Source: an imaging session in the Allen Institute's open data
# In deep visual cortex, some cells fire on a blank screen and others in the dark

About half a millimetre down in one mouse's primary visual cortex, some of the most dependable neurons fire when there is nothing to look at. When a moving pattern gives way to plain grey they usually switch on, and the next pattern switches them off. They do this far more strongly when the mouse runs. At the end of the hour the screen apparently went dark. These cells faded, and a different group took over and stayed active for a full minute.

Both groups are small, 6 to 7% of the cells each. They sit among a majority that follows a film in almost the same way whether the animal is running or has been still for many minutes. The make-up of this population also changes sharply with depth: across a few tens of micrometres, cells tuned to moving stripes go from the rule to the exception.

## The tissue and the experiment

Layer 5 is a main output of the visual cortex. From other work, its pyramidal cells collect input from the layers above and from the thalamus. Some send axons to other cortical areas and the striatum. Others, which tend to lie deeper, project to the superior colliculus and brainstem.

This session, from the Allen Institute's V1 Deep Dive project, imaged six planes from 434 to 514 µm deep, six times a second, in a field roughly 400 µm wide. That depth most likely corresponds to layer 5, although no anatomical marker confirms it. The four-month-old female mouse made the calcium indicator GCaMP6s in her excitatory neurons. She was head-fixed on a wheel and had no task. She saw drifting stripes (gratings), either filling the screen or confined to a patch, along with flashed spots, photographs, a repeated two-minute film and five minutes of grey. Judging by stray screen light in the microscope, this prolonged grey was about 1.7 times as bright as the grey between gratings. She ran 53% of the time, typically at 22 cm/s.

Many neurons appeared in several planes, so the 863 outlines amount to about 437 distinct cells, each with an approximate depth. Activity is given in SD, the standard deviation of each cell's own signal, measured from its usual level. The glow of the surrounding axons and dendrites, called neuropil, has been removed.

Most cells were visual. The film drove a repeatable time course in 83%, and 58% were tuned to the direction or stripe width of full-screen gratings. Only 12% had a receptive field that small flashed spots could map.

## Some cells fire in the gaps between gratings

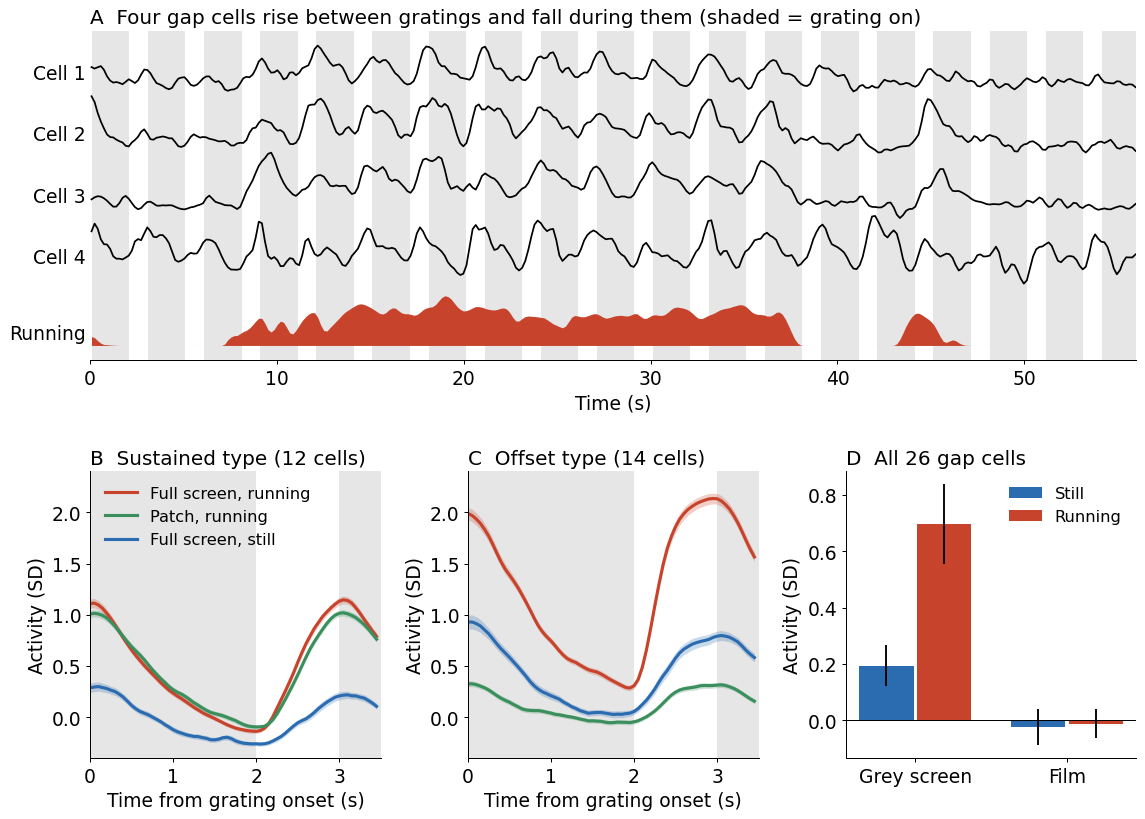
Each grating lasted two seconds and was followed by one second of grey. Forty-five cells (10%) were reliably less active during full-screen gratings than in the gaps. Twenty-six of them (6% of all cells) showed this separately in two blocks 44 minutes apart, and I call these gap cells. With the stimulus times scrambled, at most one cell passed the same test.

Gap cells began to brighten within 0.2 s of a grating's end and were halfway to their peak by 0.35 s (panels A to C). The typical gap cell rose after 79% of gratings, where chance is about 50%. What had just vanished mattered little: 21 of the 26 rose after all twelve directions of motion.

The signal belongs to the cells themselves. It was present with or without the neuropil removed, and just as large on trials without a rapid eye movement. Running speed was nearly equal during gratings and gaps. Where a gap cell also appeared in another plane, 28 of 30 such second views had the same sign, which argues against the brain moving through the focus.

Gap cells spanned a range between two behaviours, with no natural dividing line. Twelve, the sustained type, stayed active through minutes of grey as long as the mouse ran. A patch of grating silenced them almost as well as a full screen: their rise in the following gap was 0.76 SD after a patch and 0.93 SD after a full screen. The other 14, the offset type, were mostly quiet on prolonged grey. They rose by 1.63 SD after a full screen but only 0.32 SD after a patch. These are group averages, and many individual cells mixed the traits.

Neurons suppressed by contrast have long been known in the visual system. In mouse visual cortex, Millman and colleagues (2020) found such suppression common among VIP interneurons, an inhibitory class, and rare in excitatory populations, including layer 5 at 375 µm and layer 6 at 550 µm. The cells here lie between those depths and are presumably excitatory. My guess is that the sustained type has a steady drive which any nearby pattern cancels through local inhibition. The offset type looks more like a rebound from inhibition pooled over a wide area. Either could also inherit its behaviour from the thalamus.

## Running drives gap cells most when the screen is empty

The rise in the gap averaged 1.31 SD when the mouse ran and 0.49 SD when she stood still, a 2.7-fold difference. It was larger during running in 24 of the 26 cells, and the effect appeared in both blocks. Cells picked from still trials alone, which stacks the test against running, still doubled their response. For comparison, ordinary tuned cells responded 1.6 times more strongly to their best grating during running.

Among running trials, faster running went with larger gap responses (correlation 0.48). Among still trials, a wider pupil, the usual gauge of arousal, did not enlarge them, although it almost never reached its running size. There were exceptions among the cells: the fourth example in panel A keeps its rhythm after the mouse stops.

On prolonged grey, running lifted gap cells from 0.19 to 0.70 SD, almost entirely through the sustained type. The rest of the population barely moved, from 0.01 to 0.05 SD. Gap cells made up 12 of the 29 cells that followed running most closely there. During the film their average level stayed near zero in both states (panel D), although 21 of them varied repeatably with it. Flashed spots also blocked the lift. Photographs did not: there running raised gap cells by about 0.4 SD, against 0.2 SD in other cells.

As a group, then, these cells are most active when the animal is moving and there is no pattern in view. A movement-related excitation opposed by visual inhibition would produce this. Such cells could warn that self-motion is failing to produce visual motion. That remains a guess, because the display was never linked to the wheel.

## Darkness recruits a different group

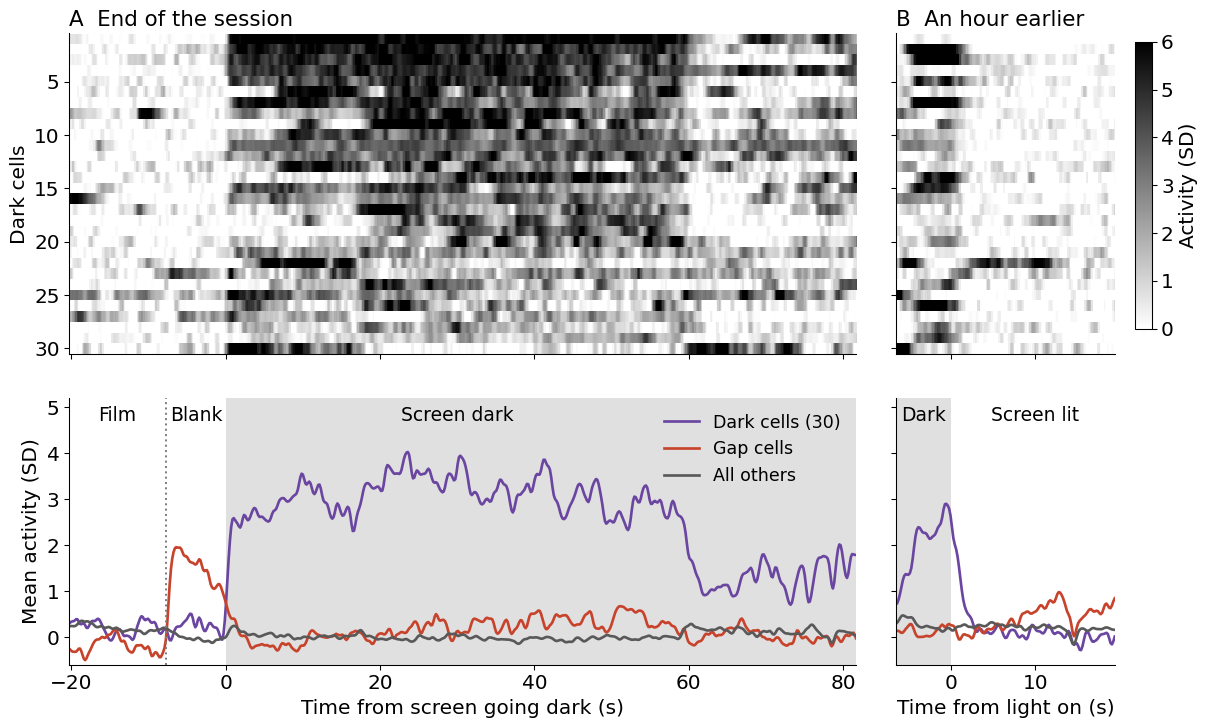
Imaging continued after the last film. For about eight seconds the screen stayed lit and the gap cells fired, at 1.5 SD. Then the stray screen light reaching the microscope dropped abruptly, and the pupil widened until it could no longer be tracked. The event was not logged, but both signs indicate that the screen went dark.

Thirty cells (7%) were far more active over the following minute than on grey, and more active than in any equally long stretch of the preceding hour. They averaged 3.1 SD, against 0.1 SD on grey. The group switched on within about a second and held its level, although individual members came and went: it stood at 2.9 SD early in that minute and 2.8 SD near its end (panel A). About three quarters of these dark cells also followed the film. Only one was also a gap cell, about the overlap expected by chance. The gap cells themselves fell to 0.3 SD, and the remaining population showed no overall rise.

One episode is thin evidence, but the recording also opened with about six seconds of apparent darkness, which played no part in choosing these cells (panel B). There the same group averaged 2.4 SD, and it dropped to zero after the light came on. Fourteen of the 30 were clearly more active in that early darkness, compared with 11% of other cells. Neither running on grey nor the widest pupils of the lit session activated the group.

The wheel was not recorded in either dark period. The gap cells may therefore have faded because the mouse stopped, and a change of behaviour may explain why the dark cells fell to 1.3 SD after 60 seconds, with the screen apparently still dark. Darkness is also not unique in having its own crew: one stretch of flashed spots pushed 26 cells to their session maximum, although a typical stretch did so for only one.

For this circuit, a grey screen and a dark screen appear to be different conditions. Sustained input from the retina's OFF pathway, or release from inhibition that light maintains, could explain the dark cells.

## Grating tuning falls away below about 480 µm

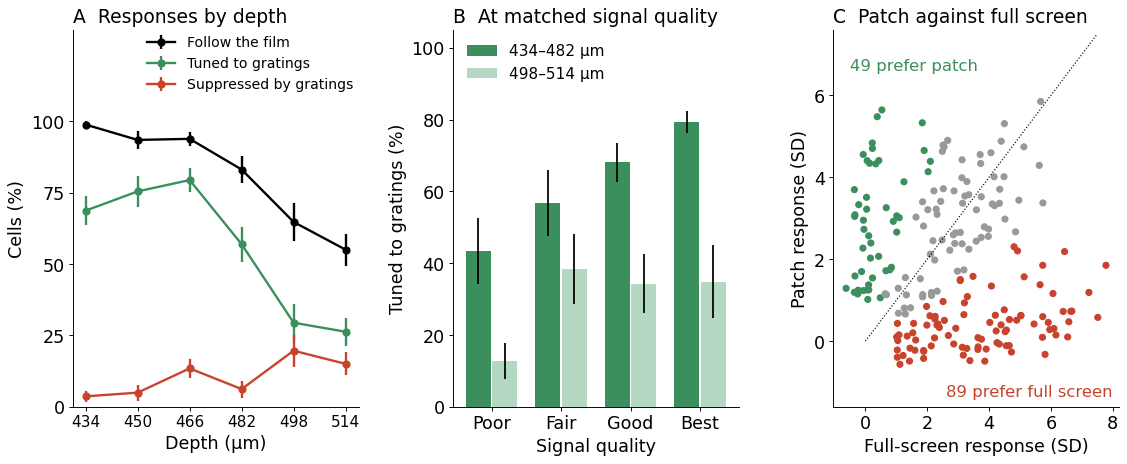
In the upper four planes, 71% of 306 cells were tuned to full-screen gratings. In the lowest two, only 27% of 131 were. Most of the fall occurred between 466 and 498 µm, from 79% to 29% (panel A). Repeatable film responses fell from 93% to 59%, and mappable receptive fields from 16% to 2%.

Deeper cells are dimmer, and poor signal does hide tuning. It does not account for the whole step, however. Among the cells with the cleanest signals, 79% of 174 upper cells were tuned, against 35% of 23 lower ones (panel B). Suppression also ran the opposite way. It was found in 17% of lower cells and 8% of upper cells, whereas dimness alone should make every kind of response harder to find. This second trend was uneven, with 13% suppressed in the sharpest plane, at 466 µm.

The volume may straddle a boundary between cell populations, perhaps between the upper and lower parts of layer 5. Cells that fire steadily and are only modestly modulated would look poorly tuned through a slow calcium indicator, and they would have activity to lose when inhibited. Their projection targets were not identified, so this explanation is untested.

## At their best grating, more cells favour the whole screen than a patch

Many visual cortical neurons respond less when a pattern extends beyond their receptive field. This surround suppression is attributed in part to somatostatin interneurons (Adesnik and colleagues, 2012). Here it dominated only a minority.

Of 211 cells with a clear grating response during running, 42% responded at least twice as strongly to their best full-screen grating as to their best patch, and 23% did the reverse (panel C). Many were close to all-or-none, answering one size and ignoring the other. Cells tuned at both sizes mostly kept their preferred orientation, with a median shift of 11°.

The full screen did not drive more activity overall. Averaged over all gratings, the responsive cells split about evenly between the sizes and reached about 0.4 SD with either. The neuropil brightened two to three times more for the patch during running, measured from the preceding gap, as did all cell bodies pooled. The patch therefore did reach this piece of cortex, and it lay over the main cluster of mapped receptive fields. Some cells that preferred the full screen may nevertheless have had fields outside it.

My guess is that the surround reinforces a cell's favourite grating while damping the others. Running may contribute, since it is known to weaken surround suppression (Ayaz and colleagues, 2013).

## The film code survives a long quiet spell

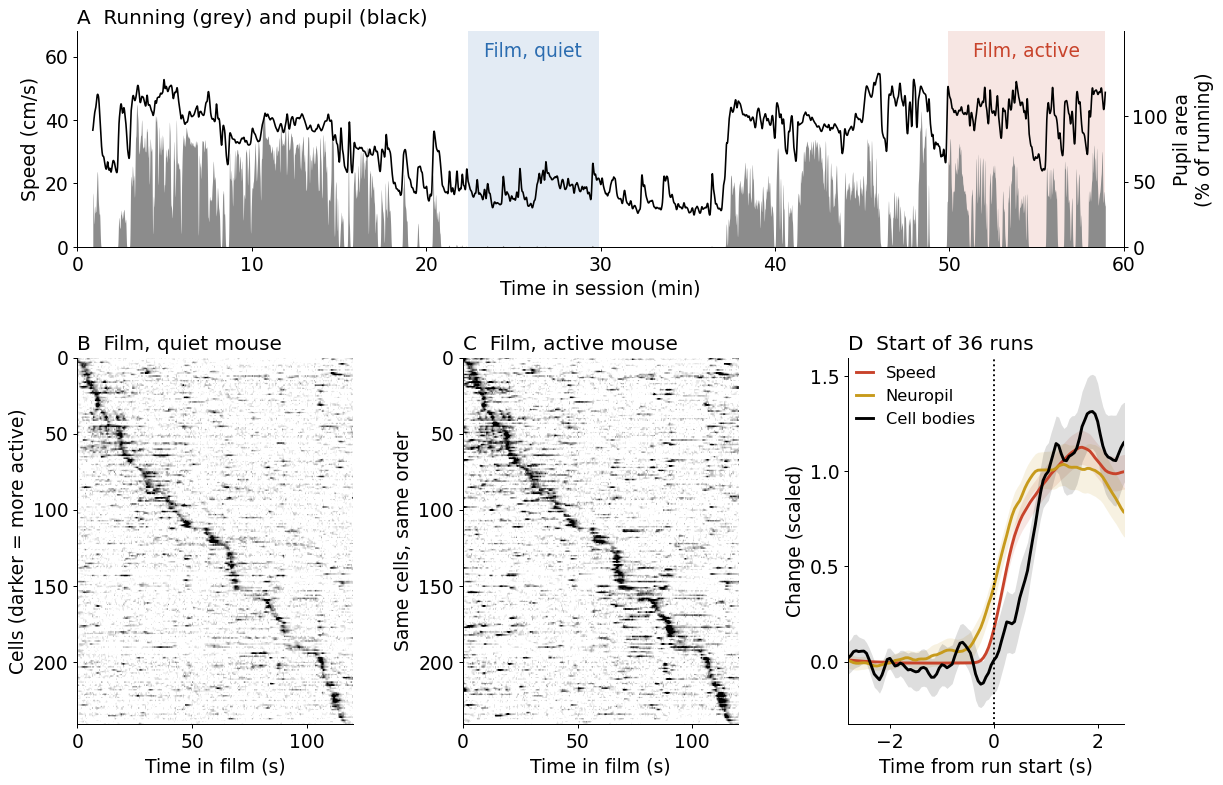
About 21 minutes into the session the mouse stopped, and she stayed still for 16 minutes. Her pupil shrank to 40% of its running area (panel A). Three complete showings of the film fell within this spell. Four more came later, when she ran 65% of the time.

The cells fired in nearly the same sequence in both states (panels B and C, with the order of cells taken from other showings). Among the 241 most reliable cells, the quiet and active time courses had a median correlation of 0.97 once trial-to-trial noise was allowed for. The population's pattern from quiet showings identified the moment in an active showing, to within half a second, 71% of the time. It scored 74% on another quiet showing, and chance is about 1%.

What changed was size. Responses were a median 1.33 times larger in the active period, and larger in 82% of these cells. Slow drift is an unlikely cause, because the gain came and went within the later period. At the cells' preferred moments, responses averaged 2.6 SD in the quiet spell, 2.8 SD during later pauses and 3.7 SD during running. In those pauses the pupil was already 1.8 times its quiet area, yet responses had hardly grown.

The amplification thus tracked movement more closely than pupil size. Acetylcholine is a plausible contributor. Yogesh and Keller (2024) found that cholinergic axons in visual cortex signal whether a mouse is running, and that activating them enlarges responses in layer 5.

## The cells rise as a run begins

Across 36 runs that began from rest, no single cell changed its activity reliably in the last 0.7 s before the wheel moved. Cell bodies reached half their eventual rise 0.3 to 0.7 s after the start, depending on how much neuropil is removed (panel D shows the later estimate). On the earlier estimate they kept pace with running speed itself.

A rapid eye movement accompanied 20 of the 36 starts, typically within a tenth of a second of the wheel's first motion; none occurred in matching windows two seconds earlier. The neuropil had completed about 40% of its rise by the time the wheel moved. That early glow could be incoming axons, local dendrites, or a slight shift of the tissue as the mouse braced herself.

The cells thus probably receive a movement signal at about the time a run begins. The indicator is too slow to show whether their first spikes just precede or just follow the first step.

## Neighbours are no more alike than distant cells

Tuned cells 20 to 50 µm apart differed in preferred orientation by 44.5° on average, and cells more than 300 µm apart by 44.6°. Random pairing gives 45°. The average correlation between two cells' film responses was within about 0.01 of zero at every distance beyond 20 µm, while a cell's own response repeated at 0.66. Gap cells, dark cells and cells with similar size preferences formed no clusters. The map of visual space was the one visible order: receptive fields shifted across the tissue, with a correlation of 0.52 between cell position and horizontal field position.

Shared trial-to-trial fluctuations were weak, with correlations of 0.01 to 0.03 depending on neuropil removal. They changed little with sideways distance and were slightly weaker between the top and bottom planes. Similar taste mattered more than proximity: pairs that liked the same moments of the film fluctuated together at 0.05 to 0.07. This fits a circuit in which cells share inputs by preference, among neighbours doing unrelated jobs.

## What this session adds

The intermingled tuning and the amplification by running agree with what is known of mouse visual cortex. The particular lesson of this volume is that some of its presumed output cells are most active when a stimulus is absent. One small group ranged from marking a pattern's end to firing on a blank view during running, and another fired in darkness. The first rests on nearly two hundred trials, the second on two unplanned episodes, and both on one mouse. Where these cells send their axons would decide who hears those messages.

